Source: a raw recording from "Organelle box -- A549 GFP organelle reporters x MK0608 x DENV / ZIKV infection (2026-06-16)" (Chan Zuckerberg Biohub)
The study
Live A549 human lung adenocarcinoma cells, each well carrying one GFP organelle marker and one mCherry virus reporter, are imaged with or without dengue (DENV) or Zika virus, and with the antiviral MK-0608 (a chemical inhibitor of viral genome replication) or its solvent DMSO.

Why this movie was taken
It is one of 16 fields of well D2, DENV plus 30 µM MK-0608; companion wells are DENV with DMSO, and uninfected with either DMSO or drug. Nobody chose it for its content. Top left: GFP-TOMM20 (mitochondrial outer membrane), maximum projection that may miss part of the cell depth. Top right: label-free phase, one plane. Bottom left: mCherry pAL40, the DENV sensor; from general knowledge, such sensors are anchored in the endoplasmic reticulum and move into the nucleus once the viral protease cuts them. Bottom right: merge, GFP green, mCherry magenta. Spinning-disk confocal, 0.353 µm per pixel, 4 frames at 0, 6, 12 and 18 h after the first; filming began a few hours after virus addition, exact delay and dose not given. Gamma 0.7, fixed contrast, bright parts can saturate; no bleaching, drift or focus correction. Cells can move, divide or detach unseen between frames.

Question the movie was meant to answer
In virus-exposed cells given MK-0608, where is the sensor signal at each time, and do the mitochondria or the cells change?

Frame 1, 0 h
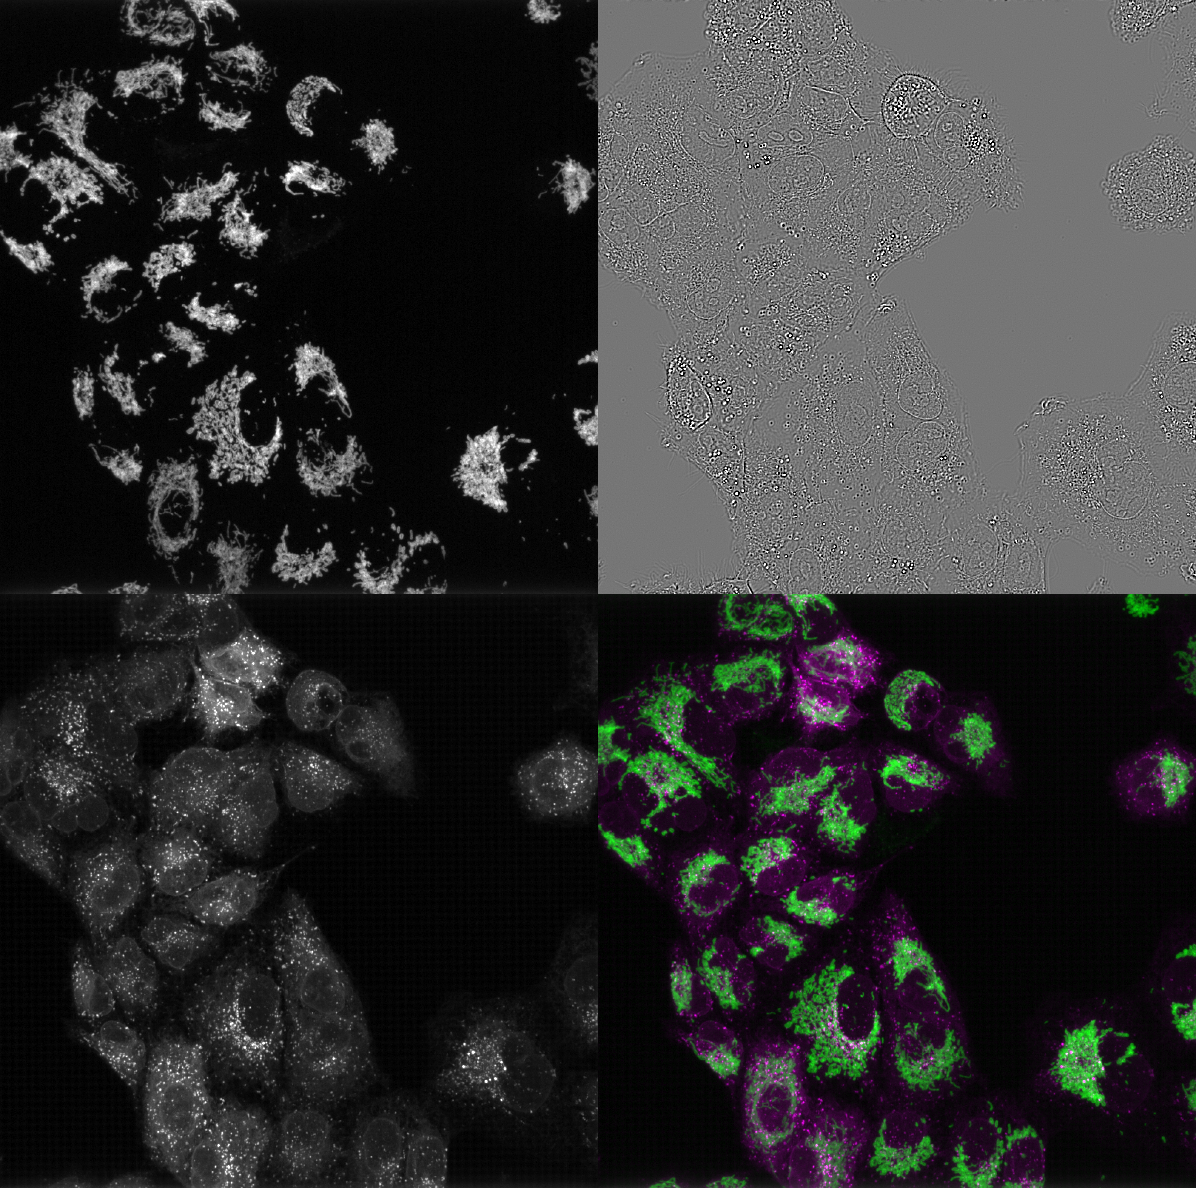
These A549 epithelial cells give dengue virus the ER membranes it needs. The incoming RNA is translated there into a polyprotein, which host proteases and the viral NS2B-NS3 protease cut, and NS5 then copies the genome in ER-derived vesicles. MK-0608, a nucleoside analogue, should block that copying but not entry or the first translation, so little protease should accumulate. The pAL40 sensor tests this: cleavage should release mCherry from the ER into the nucleus. TOMM20 matters because, in other work, dengue protease cleaves mitofusins, and infection has been reported to elongate mitochondria.

A few hours after virus addition, the sensor is mainly cytoplasmic: a diffuse haze, rims around some nuclei, and puncta often clustered beside the nucleus. No nucleus clearly outshines its cytoplasm; faint signal over nuclei could come from ER above or below them. The puncta are probably mCherry in lysosomes, where it resists degradation. Two neighbouring cells are much brighter throughout, which suggests higher expression rather than cleavage.

Mitochondria form tubular networks massed on one side of most nuclei. The cells spread in a cohesive island, except a few rounder, refractile ones that could be preparing to divide or loosening. Uncut sensor fits blocked replication, but equally early infection or uninfected cells.

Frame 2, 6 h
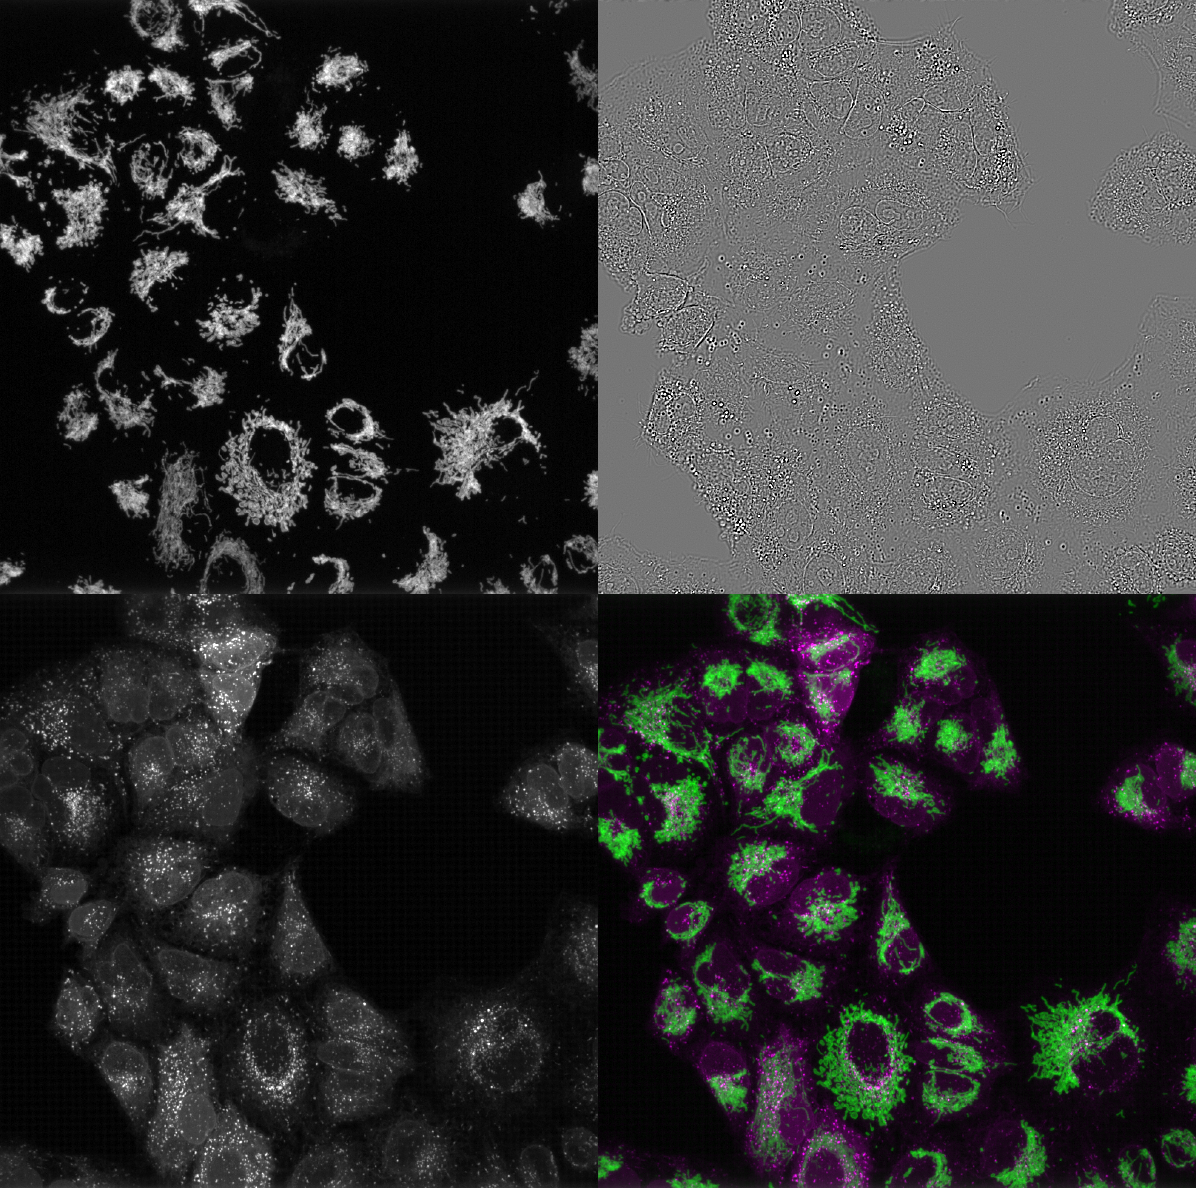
The cells keep growing and moving, with little sign of viral protease activity. At the island's free edge, the refractile cell and its neighbour have been replaced by a cluster of four cells with compact mitochondrial masses. Division probably produced them, supporting the earlier guess about the rounded cell, although mitosis fell between frames. Lower down the edge, two cells have given way to four, an elongated one and a stack of three, again probably through division, although a cell could have moved in. The large cell across the gap, which already touched the island along its lower side, has broadened that contact and closed the cleft between them by about 30 µm.

The sensor still sits mainly in cytoplasmic haze and puncta. Some nuclei look smoothly filled, at about the level of their cytoplasm, but none stands out as strongly nuclear. Uninfected cells show nuclei like these, so ER above or below the nucleus explains them as well as slight cleavage does. In infected wells without drug, a few nuclei clearly outshine their cytoplasm by this time.

Mitochondria remain tubular. In one large cell they have redistributed from a crescent to a ring around the nucleus, and the large cell at the cleft extends longer tubules outward, probably along microtubules as it spreads. Such isolated changes do not establish virus-induced elongation. MK-0608 slowing replication fits, but this field alone cannot exclude uninfected cells or slow infection.

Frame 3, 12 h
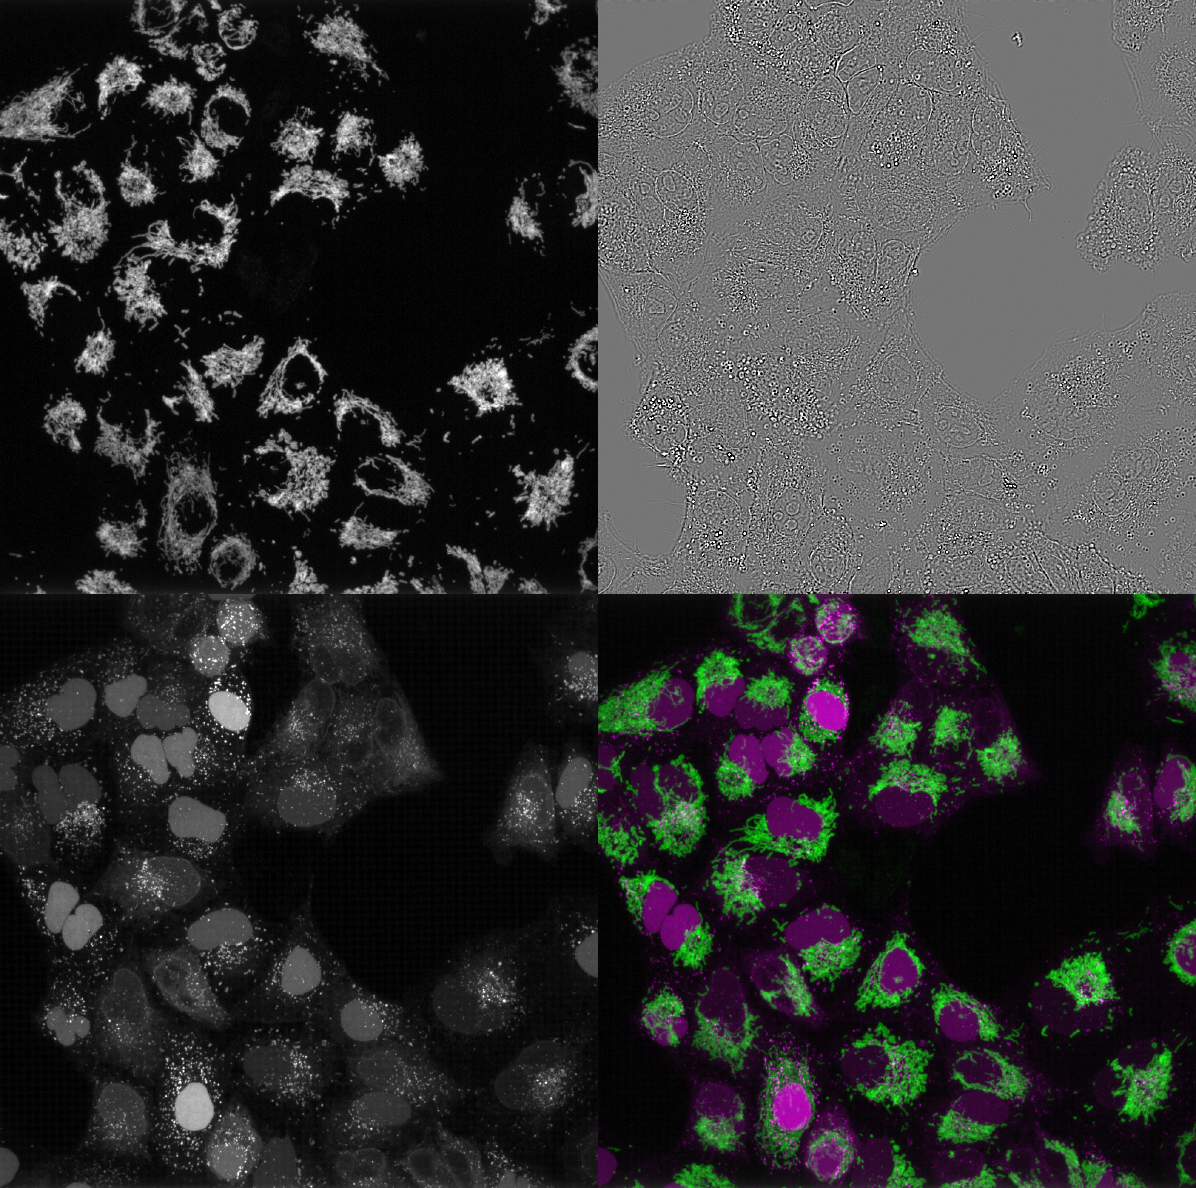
Many cells now have the sensor in their nuclei, so protease cleavage has spread through the island despite MK-0608. Smoothly filled nuclei outshine their cytoplasm in numerous cells, most strongly, by about tenfold, in two high expressers; the filled nuclei at 6 h may have been early cleavage. Uninfected cells no longer explain this: in uninfected wells, with or without drug, the sensor stays cytoplasmic, so release depends on the virus. The drug does seem to slow it, since infected fields without drug already have most nuclei filled. Residual replication could supply the protease. Incoming genomes may also contribute, since the sensor would retain and accumulate even a small cleavage signal.

The response is uneven: the four-cell cluster at the free edge keeps mainly cytoplasmic sensor, although the cell just inside it has a moderately filled nucleus, while adjacent pairs elsewhere are both positive, perhaps sisters sharing an infection. Puncta persist, as expected for mCherry in lysosomes.

Mitochondria remain tubular in positive and negative cells alike. The large cell's ring has become lopsided again, which suggests ordinary remodelling. Cells stay spread, and two small round cells near the top are probably new daughters.

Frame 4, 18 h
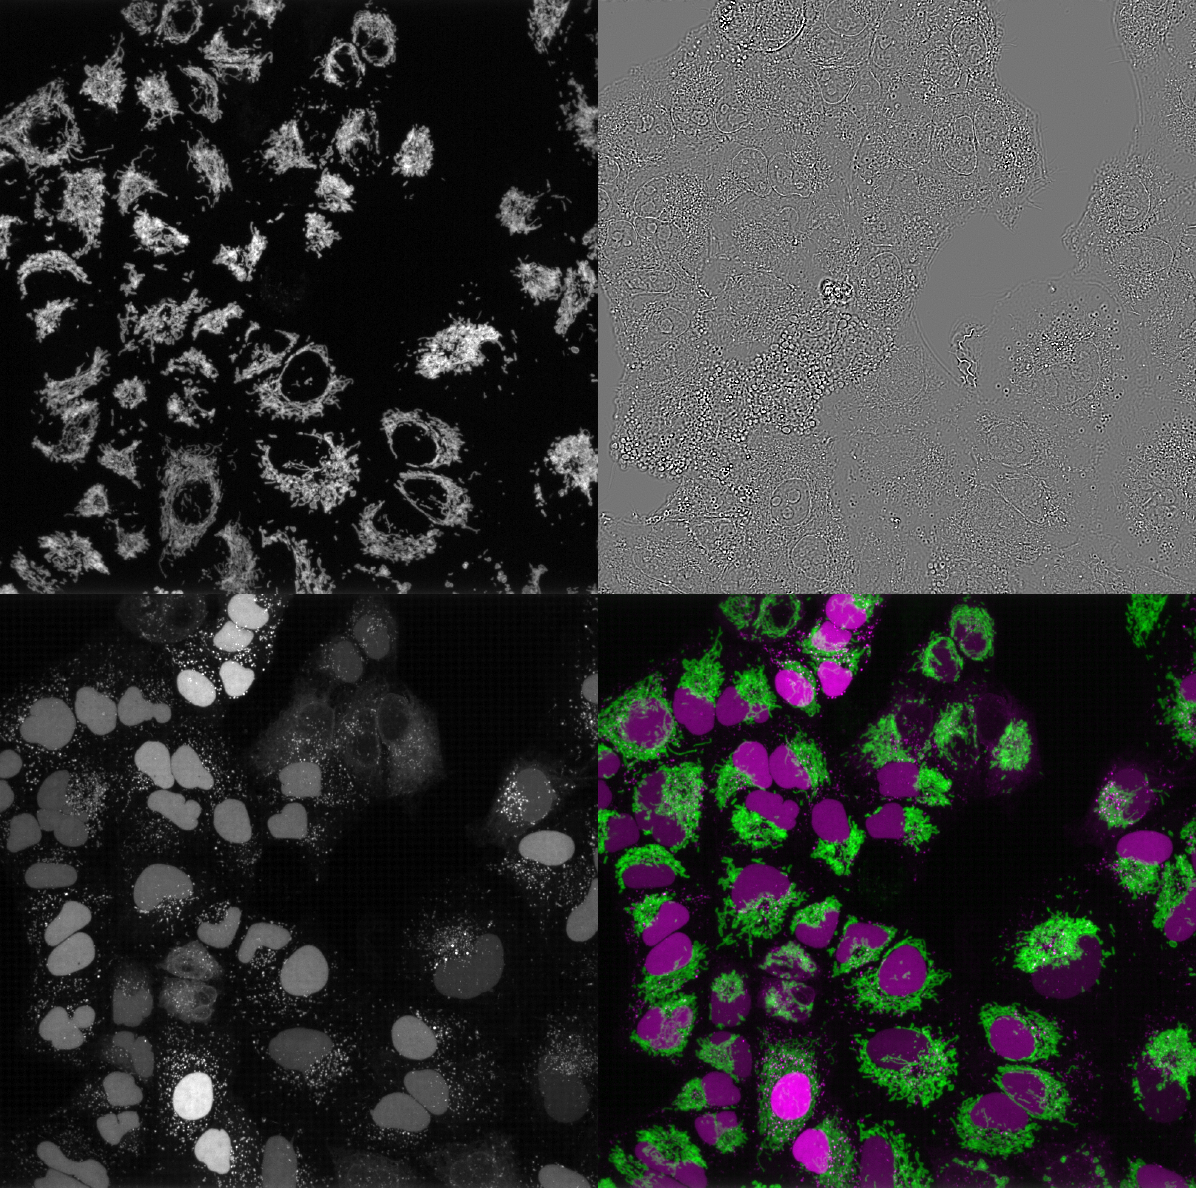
Cleavage of the sensor has now run far in most cells, so MK-0608 has delayed it rather than prevented it. Most nuclei are evenly filled, and the cytoplasmic haze around many has faded to puncta, suggesting that most of their ER-anchored sensor has been cut. Uninfected cells given the same drug show no such change, so the virus drives it. Persistent protease could do this by accumulation, without proving genome replication.

Sensor state seems to follow lineage. Near the top, the two small round cells have probably become two of four strongly nuclear cells; the others probably came from the bright nuclear neighbour. All four probably descend from two high expressers, which explains their brightness. Two compact cells with dark nuclei probably descend from the sensor-cytoplasmic cell there earlier. At the free edge, the positive cell just inside the cluster has probably divided into a strongly nuclear pair. Of the cluster itself, three cells remain cytoplasmic, while the fourth has been replaced, probably by division, by two small cells with dimly filled nuclei, so cleavage seems to have begun there too. Negative groups also persist in infected wells without drug, so they need not reflect protection by MK-0608.

Mitochondria remain tubular in positive and negative cells. Refractile granules, possibly lipid droplets or vacuoles, have spread over both types; uninfected wells carry similar patches. One cell at the edge of view has rounded and could be preparing to divide. Apart from small refractile remnants, the layer is intact.

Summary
Dengue RNA is translated at the ER, and its protease should cut the ER-anchored pAL40 sensor, sending mCherry to the nucleus. MK-0608 should block genome copying but not entry or first translation. At 0 h the A549 cells hold the sensor mainly as cytoplasmic haze, perinuclear rims and puncta, probably lysosomal mCherry. At 6 h they have probably divided at several sites, and some nuclei look faintly filled, but no more than in uninfected cells. By 12 h many nuclei outshine their cytoplasm, and by 18 h most do, with the haze around many reduced to puncta, as expected if most anchored sensor has been cut. A few cells, including three at the free edge and a compact central pair, still keep mainly cytoplasmic sensor. Mitochondria stay tubular and are repositioned around nuclei, while the layer keeps growing. Uninfected wells show no such nuclear filling, and infected wells without drug reach it sooner, so the virus causes the cleavage and MK-0608 probably delays it by several hours. The remaining protease could come from incoming genomes or incomplete inhibition; the drug's EC50 against flaviviruses is reported as 5 to 15 µM [PMC4862633], so 30 µM may leave some replication.

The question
The movie answers this largely. Sensor location is clear: mainly cytoplasmic at 0 h, still mostly so with ambiguous nuclei at 6 h, nuclear in many cells at 12 h and in most at 18 h. About 16 nuclei were clearly filled at 12 h and 39 at 18 h here (12 and 25 in a second field of the well), against 40 to 63 at 12 h and 47 to 62 at 18 h in two infected fields without drug, and none or one at either time in the uninfected fields, one with drug and one without. Cell density differs between fields and each condition is one well, so the size of the delay is uncertain. A similar sensor in untreated infected cells began moving about 8 h after infection and was half-way by about 14 h [PMC9640912]. Mitochondria move and change arrangement, but show no evident fragmentation or consistent elongation, and positive and negative cells look similar, as do infected and uninfected wells; crowded projections could hide subtle changes. Cells spread, probably divide and gain refractile granules, without widespread loss, although detachment between frames could be missed.

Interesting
1. Neighbouring cells often share a sensor state at 12 and 18 h: bright pairs, a negative free-edge group and a negative central pair. Sisters may inherit infection, cleaved sensor or high sensor expression, or share an escape from infection. Negative groups also persist in infected wells without drug, so they need not be cells the drug protected. Patchiness is clear; lineage is moderately likely. Track divisions every 10–15 minutes, then stain for NS3 and double-stranded RNA.

2. Several sensor-filled nuclei are kidney-shaped or lobed at 18 h, some indented beside the mitochondrial mass. Lobed outlines are already visible as ER rims at 6 h and also occur in uninfected wells, so infection is not needed. The centrosome region may press on the nucleus, or division may have gone wrong. The shapes are clear, but the cause is uncertain. Compare the frequency of lobing in DNA- and centrosome-stained nuclei across all wells.

3. Refractile granules accumulate over a patch of the island by 12 h and spread by 18 h, over both positive and negative cells. They could be lipid droplets or vacuoles. Similar patches appear in uninfected wells with and without drug, so neither virus nor drug is required; crowding or secreted signals could be. Confidence is low to moderate, since focus contributes. Stain with BODIPY and LysoTracker across wells at matched density.

